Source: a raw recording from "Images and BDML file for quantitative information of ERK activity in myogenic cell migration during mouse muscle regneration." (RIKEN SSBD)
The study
Hindlimb muscle of live mice was injured with cardiotoxin and imaged by two-photon microscopy. At 3 days after injury, mice were filmed before and after injection of DMSO, a MEK inhibitor or a CDK inhibitor, to study myogenic cell migration.

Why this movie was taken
It is one recording of many, apparently the untreated baseline of a mouse later given DMSO vehicle (inferred from file names); no injection occurs within it. R26R-EKAREV/Pax7-CreERT2 mouse. Green: nuclei of Pax7-lineage myogenic cells (satellite cells and progeny) with the EKAREV-NLS biosensor; CFP and FRET are summed, so brightness does not report ERK activity. Magenta: tdKeima in non-recombined cells, mainly myofibres. Channel identities are inferred; autofluorescence and bleed-through are possible. Single field, 9 frames about 5 min apart (0-41 min), 0.795 µm per pixel, excerpted from a longer session. Each frame projects a 90 µm stack (green maximum, magenta mean). Files were joined at frames 3, 5 and 8, where focus and brightness can step. Sideways drift was corrected, but depth drift and tissue deformation remain, so nuclei can fade, appear or shift together.

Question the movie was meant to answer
How, if at all, do the positions and shapes of myogenic nuclei change in regenerating muscle before any injection?

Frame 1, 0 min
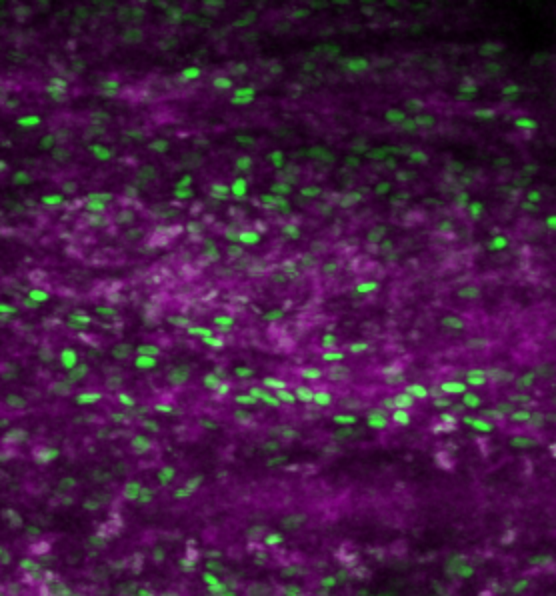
Three days after cardiotoxin, this muscle has become crowded with the cells that will rebuild it. Satellite cells normally lie quiescent between a myofibre and its basal lamina. In other studies of this injury, the toxin kills fibres and also thins the satellite cells, by about half within 18 hours, but leaves a laminin ghost around each fibre (PMC4726569); macrophages clear the debris while the surviving satellite cells divide, migrate along the emptied sleeves ("ghost fibres", PMC11106391) and later fuse into new fibres. The EKAREV-NLS sensor marks the nuclei of the Pax7 lineage, so their positions and shapes can be followed, but not their ERK activity in this summed signal.

Many labelled nuclei are elongated along one shared axis, presumably the fibre axis, and some line up in files, as expected of myoblasts confined by the old sleeves. Others are rounder or tilted, perhaps turning, preparing to divide or simply seen end-on. Close side-by-side pairs could be recent daughters, but also neighbours at different depths superimposed by projection. tdKeima forms a diffuse, patchy background without clear fibre outlines, compatible with degenerating fibres, though averaging through depth would also blur intact ones; the brighter clumps may be debris or autofluorescent phagocytes.

A single frame cannot show migration. The coming 41 minutes test whether individual nuclei move relative to their neighbours, and along which axis, before any injection.

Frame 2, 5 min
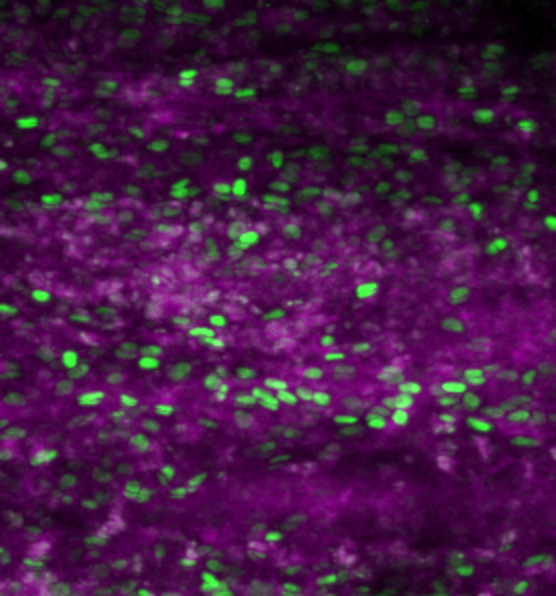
Most Pax7-lineage cells hold position over these five minutes, with their nuclei keeping the same neighbours, files and long axes. That fits cells held in narrow tracks, such as the old basal-lamina sleeves, though five minutes is short for a migrating myoblast.

A few nuclei are candidates for real movement. One beside the obliquely stacked pair left of centre shifts roughly a third of its length along the fibre axis and looks rounder, while the pair barely moves. A nucleus right of centre also shifts lengthwise and tilts, unlike the one just below it. Such local differences are hard to explain by whole-field drift and could be myoblasts advancing, but uneven tissue deformation could also contribute, and one step does not establish migration.

Correction: some close parallel "pairs" are probably not daughters or neighbours, because several single nuclei now look doubled and one doubled nucleus looks single, as expected if tissue moves between slices of the projected stack. No division is evident.

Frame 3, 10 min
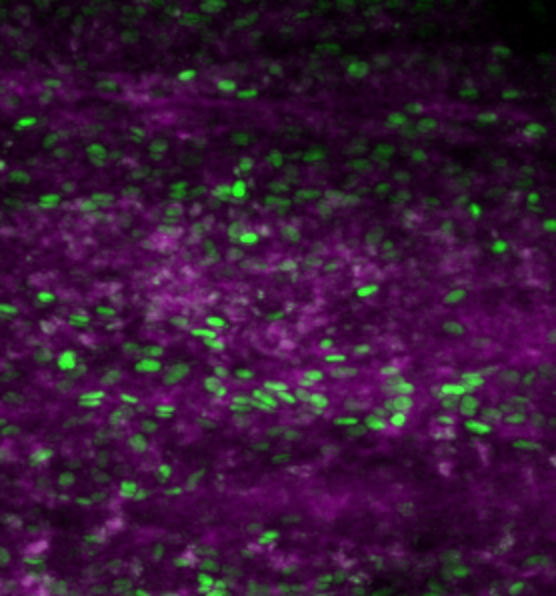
Myogenic cells remain largely in place, with most files and neighbour relations recognisable after 10 minutes, so any migration is slow or confined to a few cells. The first candidate slows but keeps its gain: beside the oblique pair, its nucleus edges a little further in the same direction, while the nearer member of the pair shifts slightly the other way. Elastic tissue distortion would more likely have sprung back, so slow crawling becomes a better explanation, though the step is small and crosses a file join. The right-of-centre candidate also moves only slightly, and keeps the tilt it gained by 5 minutes.

At the left, one bright nucleus shifts along the fibre axis by roughly a quarter of its length, more than the dimmer nuclei nearby, making it a new but unproven mover. The bright upright nucleus below it becomes broader and lobed; the cell could be squeezing or changing orientation, but overlap or motion during the stack could give that outline. It does not show division.

Doubled outlines continue to appear in some nuclei and vanish in others, supporting the motion explanation. Widespread brightness changes probably reflect depth or a file join, not altered ERK activity.

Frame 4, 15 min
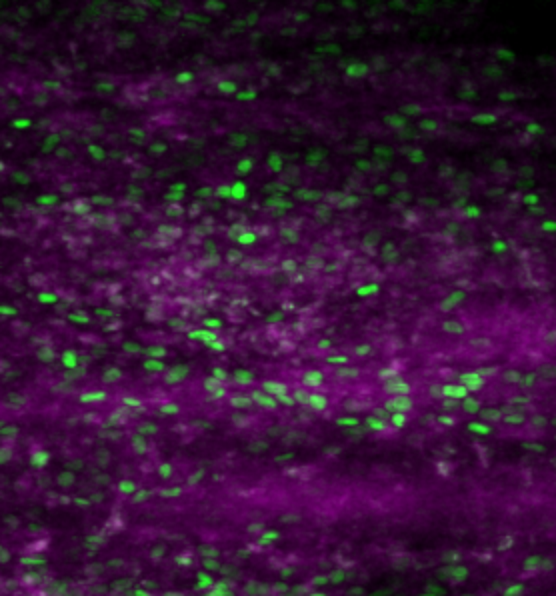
Most Pax7-lineage cells still hold their files and neighbours at 15 minutes, so sustained migration remains unproven for the population. Upper-left nuclei shift slightly one way along the fibre axis while several lower-left nuclei shift the other way. No file join falls in this interval, so shear of the tissue is the simpler reading, although unequal crawling could add to it. The bright left-hand candidate barely advances, and the upright nucleus below it moves a little further the same way, so this step says nothing for independent crawling. The nucleus beside the oblique pair edges on once more in its earlier direction while the pair stays.

The best remaining candidate for an active cell is right of centre: its nucleus tilts further from the fibre axis and becomes longer and relatively narrower, while the one just beneath keeps its place and orientation. That cell may be turning or threading through a gap, though a changed optical plane could contribute.

The upright nucleus is a compact oval again and several parallel "pairs" nearby have become single nuclei, so its earlier lobing was probably motion during the stack. No division is evident.

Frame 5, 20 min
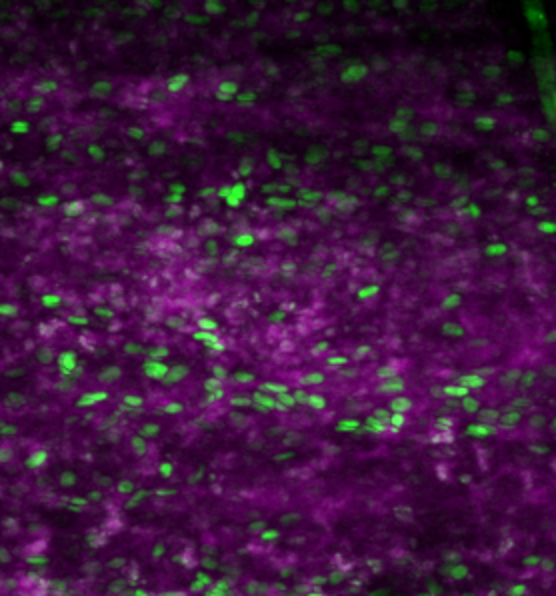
Most Pax7-lineage cells keep their files and neighbours through 20 minutes, so any migration remains slow or limited to a few cells. The nucleus beside the oblique pair is now the strongest candidate: it broadens and shifts another third of its length along the fibre axis, in the same direction as every earlier step, while the pair stays or moves slightly the other way. Slow crawling at uneven speed explains this better than back-and-forth tissue slip. The bright left-hand nucleus also gains a little in the opposite direction, while the dim nuclei below it stay.

The right-of-centre nucleus is shorter again and has hardly moved, so its stretching at 15 minutes was probably a depth or motion effect. It nevertheless keeps a clear tilt to the fibre axis that it did not have at 0 minutes, so the cell or the track it lies in may really have turned.

Bright nuclei across the muscle look lobed or doubled again, including the upright one at the left. Their simultaneous change argues for motion during the stack rather than division. A new recording starts here, and the smoother tdKeima bands have faded, probably because a different depth was sampled rather than because fibres broke down. The long strand newly visible beyond the tissue edge is far too large for a nucleus and may be an autofluorescent hair or fibre.

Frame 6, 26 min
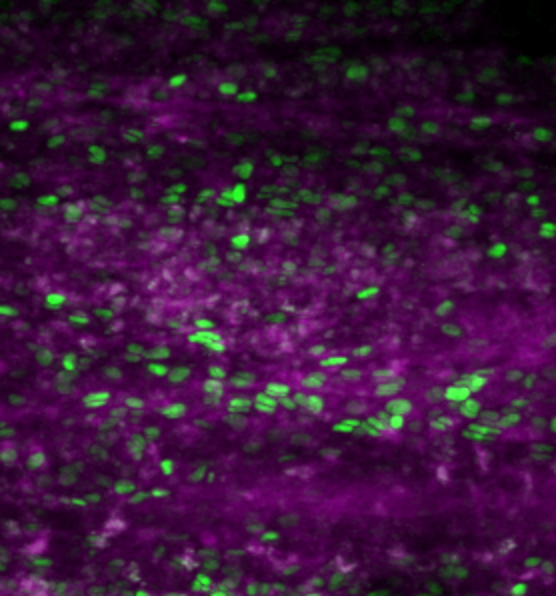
Most Pax7-lineage cells still keep their files and neighbours at 26 minutes, but one myoblast becomes a stronger candidate for crawling. The right-of-centre nucleus, which had hardly moved by 20 minutes, advances about two-fifths of its length along its own tilted axis, closing on the cell beneath it. That neighbour and the bright elongated nucleus to the left hardly move, so simple tissue drift is a poor explanation. No file join falls in this interval, which makes a sampling jump less likely, though a depth shift could still contribute.

Other nuclei also move on their own. The one beside the oblique pair advances about a fifth of its length in its usual direction while the pair stays. The bright left-hand nucleus moves about a quarter of its length the opposite way; some nuclei lower down move with it, but the upright one and the dim ones just beneath shift much less, so tissue slip accounts for only part of its step. A bright nucleus just above the centre also slides along the fibre axis. In the lower left, a flat nucleus draws further from its tilted neighbour, the distance between them growing from about 29 to 36 µm.

Single nuclei now appear as stacked parallel bars in many files, again favouring motion during the stack over division. The smoother tdKeima bands return as the strand disappears, consistent with a changed depth rather than rapid fibre repair.

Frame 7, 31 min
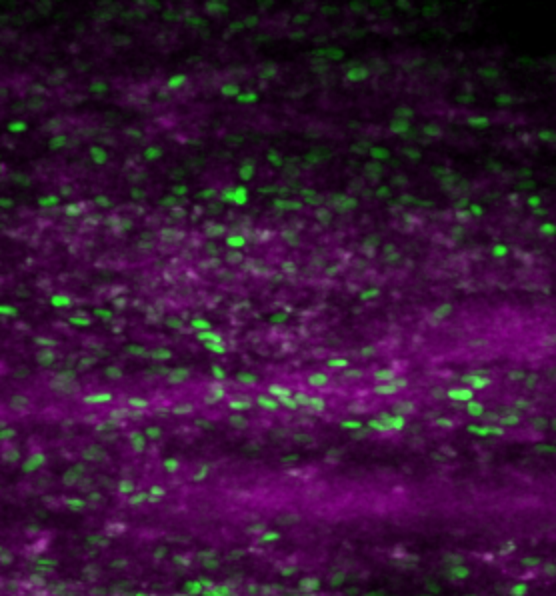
Most Pax7-lineage cells again keep their files and neighbours, but a collective displacement is added to individual ones. Across the lower-central muscle, many nuclei slip the same way along the fibre axis by about 2 µm, an eighth of their length and more in a few, while those nearer the upper edge barely move. This is better explained by tissue shear than by many myoblasts crawling in unison, and no file join falls in this interval.

Against that slip, the nucleus beside the oblique pair moves on in its own direction while the pair goes the other way, so the two separate by roughly 5 µm. Shear carrying neighbours together cannot easily do this. The right-of-centre nucleus also advances further along its tilted axis, against the slip, and looks longer. The cell beneath it has faded, so a changed depth could explain some of that shape. The bright left-hand nucleus advances further than the dim nuclei below it. The upright nucleus at the left and another bright nucleus nearby are lost, probably by leaving the sampled depth rather than by dying or migrating.

Many stacked bars have become single ovals, with no sign of division. Smooth tdKeima bands stand out more, probably because intact fibre regions are better sampled.

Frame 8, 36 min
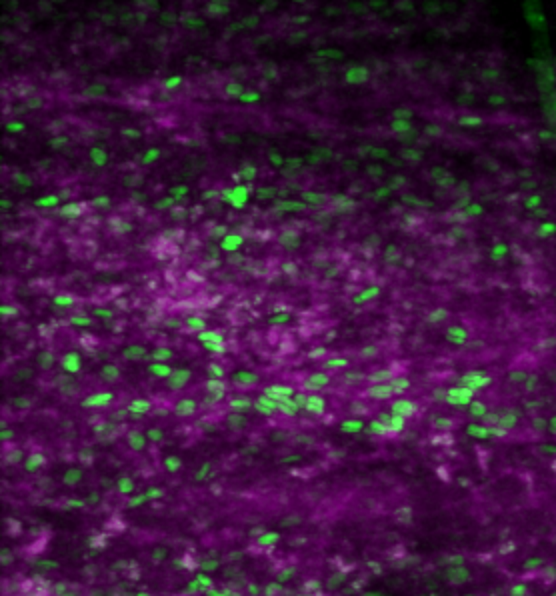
Most Pax7-lineage cells remain in their files at 36 minutes, and the collective slip at 31 minutes does not continue: nuclei across the lower-central muscle mostly stay where it left them. That favours brief tissue movement over sustained crawling for these cells.

The nucleus beside the oblique pair shifts another quarter of its length along the fibre axis while the pair and other nearby nuclei barely move. It has taken every step since 0 minutes in the same direction, so it looks like a myoblast migrating steadily, not jostling. The bright left-hand nucleus likewise continues the opposite way past dim neighbours that stay. The right-of-centre candidate edges further along its tilted axis but is shorter and rounder, so its lengthening at 31 minutes was probably a depth or motion effect, not stretching during migration.

A new recording starts here. The upright nucleus at the left and the cell beneath that candidate reappear, supporting loss by depth change rather than death. As at 20 minutes, also a new recording, the strand returns and the smooth tdKeima bands fade, while single nuclei become parallel bars. These changes fit altered depth and motion during the stack, not fibre breakdown or division.

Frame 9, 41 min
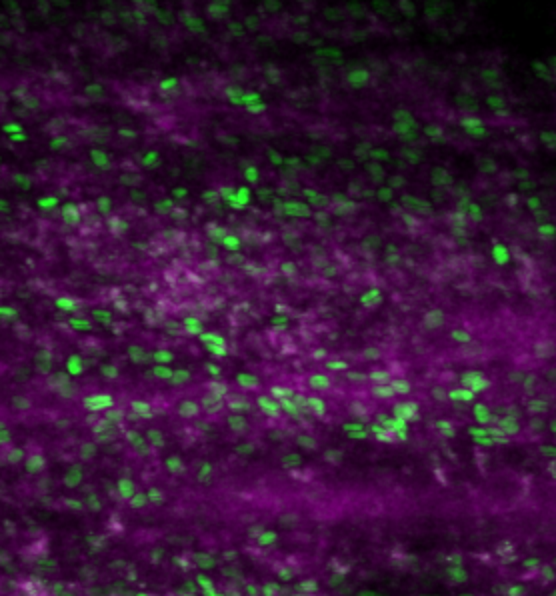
Most Pax7-lineage cells finish the baseline in the same files and long-axis alignments, but a few have clearly migrated. The nucleus beside the oblique pair moves on again as the pair shifts the other way; it has now travelled about 25 µm, nearly two nuclear lengths, without reversing. The right-of-centre nucleus also continues obliquely, away from the cell beneath it, and ends about 35 µm from its start, rounder and dimmer, so the large step at 26 minutes was part of a longer journey. Nuclei at the left, including the bright candidate and the upright one, shift slightly together in this interval, which looks like tissue movement, yet the bright one has gained about 23 µm overall while the dim nuclei below it gained almost none.

Several compact nuclei in the lower files become parallel bars, while the doubled nucleus below the right-of-centre tissue gap becomes a single oval. These opposite changes favour motion during the stack over division. The strand disappears and a smooth tdKeima band strengthens, again consistent with a depth change; no file join falls here.

Before injection, then, nuclear order is largely stable for 41 minutes, with a minority of cells crawling through it at roughly 0.5 to 0.9 µm per minute. Slower crawling by the others, perhaps limited by the old sleeves, would be hard to separate from tissue deformation.

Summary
Three days after cardiotoxin, Pax7-lineage cells are rebuilding this muscle. In other studies, they divide and migrate along surviving basal-lamina sleeves (PMC11106391), then fuse. Here most nuclei keep their files and long-axis alignment from 0 to 41 min, but a minority travel.

The bright left-hand nucleus advances steadily along the fibre axis by about 23 µm, more than its own length, past nearly stationary dim neighbours. The nucleus beside the oblique pair covers about 25 µm in the opposite direction, never reversing, while the pair drifts slightly against it. The tilted right-of-centre nucleus moves about 35 µm obliquely past the cell beneath it, with its largest steps at 5 and 26 min. Others move less conspicuously: a bright nucleus just above the centre slides about 16 µm, and in the lower left a flat nucleus and its tilted neighbour part from about 11 to 44 µm.

Regional shear is superimposed, notably at 15 and 31 min. Synchronous doubling of nuclei is probably motion during the stack. I saw no convincing division.

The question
Partly answered. Before injection, most myogenic nuclei hold their relative positions, while a few move one to just over two nuclear lengths in 41 min, at roughly 0.5 to 0.9 µm per minute, mainly along the fibre axis and in both directions. Of about 150 nuclei that could be followed throughout, roughly one in eight moved more than 12 µm relative to its neighbours; this is approximate, because about half of the nuclei could not be followed. Migration is likely for at least the left-hand nucleus, the one beside the oblique pair and the right-of-centre one.

Shape is not answered clearly. Elongated nuclei predominate throughout. The right-of-centre nucleus tilts from the fibre axis by 5 min and stays tilted, but the lobing and parallel bars, strongest at 41 min and weakest at 15 and 31 min, mostly reflect motion, and rounding may reflect depth. The movie cannot establish ERK dependence or a firm population migration rate.

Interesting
1. *Opposite travel along one axis.* The followed nuclei that moved furthest divide about evenly between the two directions. Intravital work elsewhere found migration in both directions along ghost fibres (PMC11106391), so the sleeves may guide cells without imposing a shared direction. I am fairly confident of the movement, less so of its cause. Tracking many cells in 3D against second-harmonic collagen, with laminin staining afterwards, would test it.

2. *An oblique traveller.* The right-of-centre nucleus leaves its original row and ends rounder and dimmer. Its cell may be crossing between sleeves or moving deeper along a tilted one. Confidence is good for displacement and low for crossing, as depth is not resolved. Unprojected stacks with a membrane label and labelled lamina would distinguish these.

3. *Shared advance of lower-left files.* Several nuclei there shift the same way by 10 to 20 µm over 41 min, while dim neighbours stay or slip slightly back and the tdKeima pattern shows no matching shift. This could be collective streaming, but shear confined to one depth is still possible, because tdKeima is averaged through the stack. Collagen and tdKeima landmarks at matching depths should move with the nuclei if it is shear; contractile or MEK inhibition could then test active migration.

